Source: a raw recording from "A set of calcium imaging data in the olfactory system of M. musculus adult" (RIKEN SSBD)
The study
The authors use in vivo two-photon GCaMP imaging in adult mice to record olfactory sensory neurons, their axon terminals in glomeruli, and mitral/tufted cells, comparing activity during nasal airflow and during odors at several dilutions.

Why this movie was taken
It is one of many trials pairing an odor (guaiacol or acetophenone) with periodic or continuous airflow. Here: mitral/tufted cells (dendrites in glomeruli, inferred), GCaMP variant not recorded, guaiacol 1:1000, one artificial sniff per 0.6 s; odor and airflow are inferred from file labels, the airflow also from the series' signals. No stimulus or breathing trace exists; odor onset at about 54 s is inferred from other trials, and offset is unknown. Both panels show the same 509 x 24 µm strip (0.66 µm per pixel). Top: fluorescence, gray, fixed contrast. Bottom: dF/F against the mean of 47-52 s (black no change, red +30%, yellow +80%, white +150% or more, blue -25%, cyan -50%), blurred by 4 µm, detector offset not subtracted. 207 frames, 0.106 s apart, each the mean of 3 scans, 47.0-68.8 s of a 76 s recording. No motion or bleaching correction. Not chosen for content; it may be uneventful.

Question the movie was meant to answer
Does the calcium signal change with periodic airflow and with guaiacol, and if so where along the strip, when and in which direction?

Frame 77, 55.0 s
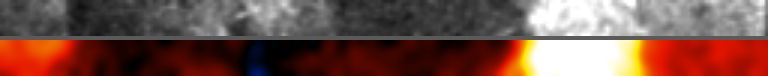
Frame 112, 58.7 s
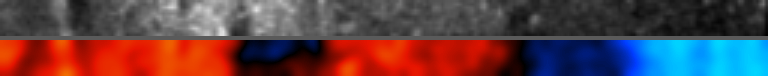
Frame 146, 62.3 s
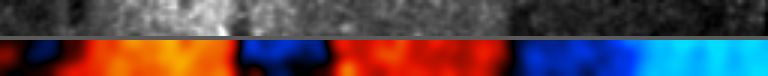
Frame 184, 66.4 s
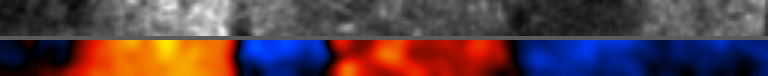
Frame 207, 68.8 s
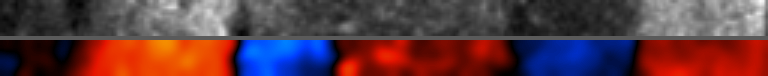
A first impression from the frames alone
Odor moves the middle tufts to a different phase of the airflow cycle, and the shift outlasts the odor. Seen: middle tufts have small pulses before odor; from about 55.2 s they gain a raised level and strong pulses every ~0.6 s, visible as regular bands in the kymograph to the end. Measurements in the notes put their peak ~0.2 s later in the cycle, as far as antiphase to the far end at 68.8 s, while the outermost 45 µm keeps the old beat. Known: odors can change the sniff phase of mitral/tufted firing. Inference: the persistence 7 s after probable odor offset suggests a change of circuit state, such as rhythmic inhibition in the airflow-driven phase followed by rebound, rather than slow odor delivery.

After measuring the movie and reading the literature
Smell changes glomerular timing, and the change lingers
In one recording of a mouse's smell center, a smell made one cluster of nerve cell branches brighten almost half a puff later in each puff of nasal air, and this late timing lasted about 8 seconds after the smell had apparently stopped, for reasons the recording cannot settle.

The cause could not be tested: there is no odor, flow, sensory-axon or inhibition measurement, and the exact condition has one trial.

What is seen is clear. Before guaiacol, all six territories brighten once per airflow puff (0.5986 s), the middle one, D, about 90 ms after the far end, F. With odor, F is suppressed and D rises. Over about 2 s D's beat slides to about 320 ms, half a cycle from F's old beat, and doubles in size. Odor probably ends near 60.9 s, when the left edge, A, drops. D keeps the late timing to the end of the excerpt: 6 of 6 post-odor windows are shifted by 100-145°, against at most 7° within baseline.

The middle is not alone: B and C also stay late, so 3 of 6 territories do. The others do not simply return. At the end A and F are 15° and 21° early, and E, still weak, is 62° early. These advances are opposite in sign to D's shift, so a moved clock does not explain D. Slow indicator decay adds less than 90° and shrinks pulses, whereas D's grow; for B and C this argument is weaker. F is nearly silent when D shifts, puff-locked lateral motion is about 0.04 µm, and three-scan averaging preserves a 220 ms shift.

The other movies narrow the claim. During guaiacol, D is late in 2 of 2 trials, 261 and 282 ms after A, so this is an odor response that does not need the airflow puffs. With continuous airflow, D has no detectable post-odor beat in 2 of 2 movies, although a small injected beat is recovered. D's lingering beat thus needs puffs. In both acetophenone trials D is shifted just after odor, but to a different phase, and its later beat is too weak to use. B is late in 3 of 3 periodic trials; C reverts at once in the two acetophenone trials.

Two causes remain almost level. Residual odor in each puff (about 45%) predicts that D's late phase equals its odor phase, as seen here. A changed circuit state (about 40%) better fits acetophenone, where the two phases differ. The first reader's inference of a circuit state rather than slow odor delivery is therefore only partly supported.

Odor-dependent timing is known. The nearest paper I opened, PMC7378796, reports mostly earlier mitral firing and unchanged tufted timing. The probable source, Iwata et al. 2017, has phase coding as its title but could not be opened. What may be new is a later phase that outlasts odor; my search could not reach the two papers most likely to contain it.

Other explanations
1. Residual odor carried in by each puff: about 45%. For: D's late phase equals its odor phase in 136, and D stays raised after odor in 136 and 133. Against: A stops sharply at 60.9 s; E, the largest responder, shows no odor-like pulses; acetophenone D lags differ from its odor lags. Not excluded: E may be inhibited and A insensitive. Loss of the beat in continuous airflow is predicted by this rival as well.

2. Indicator decay: under 3%. One slower exponential adds less than 90°, 27-62° for realistic values, and shrinks pulses; D shifts 111-133° and grows. B alone (83°) and C, whose pulses shrink to x0.22-0.34, are less secure against it; a multi-stage delay could mimic C.

3. Changed sniff timing: under 3% for D's shift. A, E and F do not move late with it at the end. Their 15-62° advance could include a small clock change, far below D's shift and of opposite sign.

4. Light from neighbors or neuropil: about 3%. F is nearly silent (0.003-0.005) when D's shift is large, and removing all or half of D's old component leaves 306-344 ms.

5. Motion: about 2%. Puff-locked lateral shift 0.056 display pixels, about 0.04 µm; axial motion untested.

6. Averaging, projection or excerpt: under 2% for the shift. Simulated 28 Hz pulses averaged over 3 scans keep a 220 ms difference as 220 ms. Phases come from linearized gray, not the dF/F colors. The excerpt ends at 68.8 of 76 s, so the end of the persistence is not seen.

7. Free-running rhythm: under 5% for D; less certain for B and C.

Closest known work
Nearest opened: PMC7378796. Same: odor changes the sniff timing of mitral/tufted activity, with inhibition limiting timing. It reports putative mitral cells firing earlier (206.7 against 268.6 ms) and putative tufted cells keeping their time with early hyperpolarization. Left as new: a later rather than earlier phase in some glomeruli, outlasting apparent odor end.

PMC6597857 (opened in passages): artificial inhalation, two-photon imaging, diverse mitral/tufted latencies, with feedforward inhibition proposed for late ones. The passages do not address post-odor timing.

PMC3610170 (opened in passages): mitral/tufted GCaMP2; apparent offset responses from sniff bursts. Here airflow is artificial.

PMC3432043 (opened in passages): respiratory membrane potential and discharge patterns; not this result in the passages.

PMC4672005 (abstract only): mitral/tufted time profiles change with concentration and adaptation.

Iwata et al. 2017 (not in the open collection as searched, not opened): same concept. Patterson et al. 2013, odor "afterimage": a lead from memory; the PMC3761593 attempt found no open paper.

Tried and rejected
Rejected: that only the middle shifts (3 of 6 territories do in 136), and that the left edge keeps the old beat throughout. My first overlapping-window intervals were replaced by non-overlapping ones for post-odor shifts. Indicator decay, old-component removal, sub-blocks and lateral motion: a check. Averaging simulation, baseline split null and injected-beat control: a check. The dF/F colors clipped in my plot and were not measured. Fixed-clock phases in continuous movies outside odor are not interpretable. B in 132 at 61.2-65 s (±59°) and D in 131 and 132 at 65-68.85 s (small amplitude) are weak.

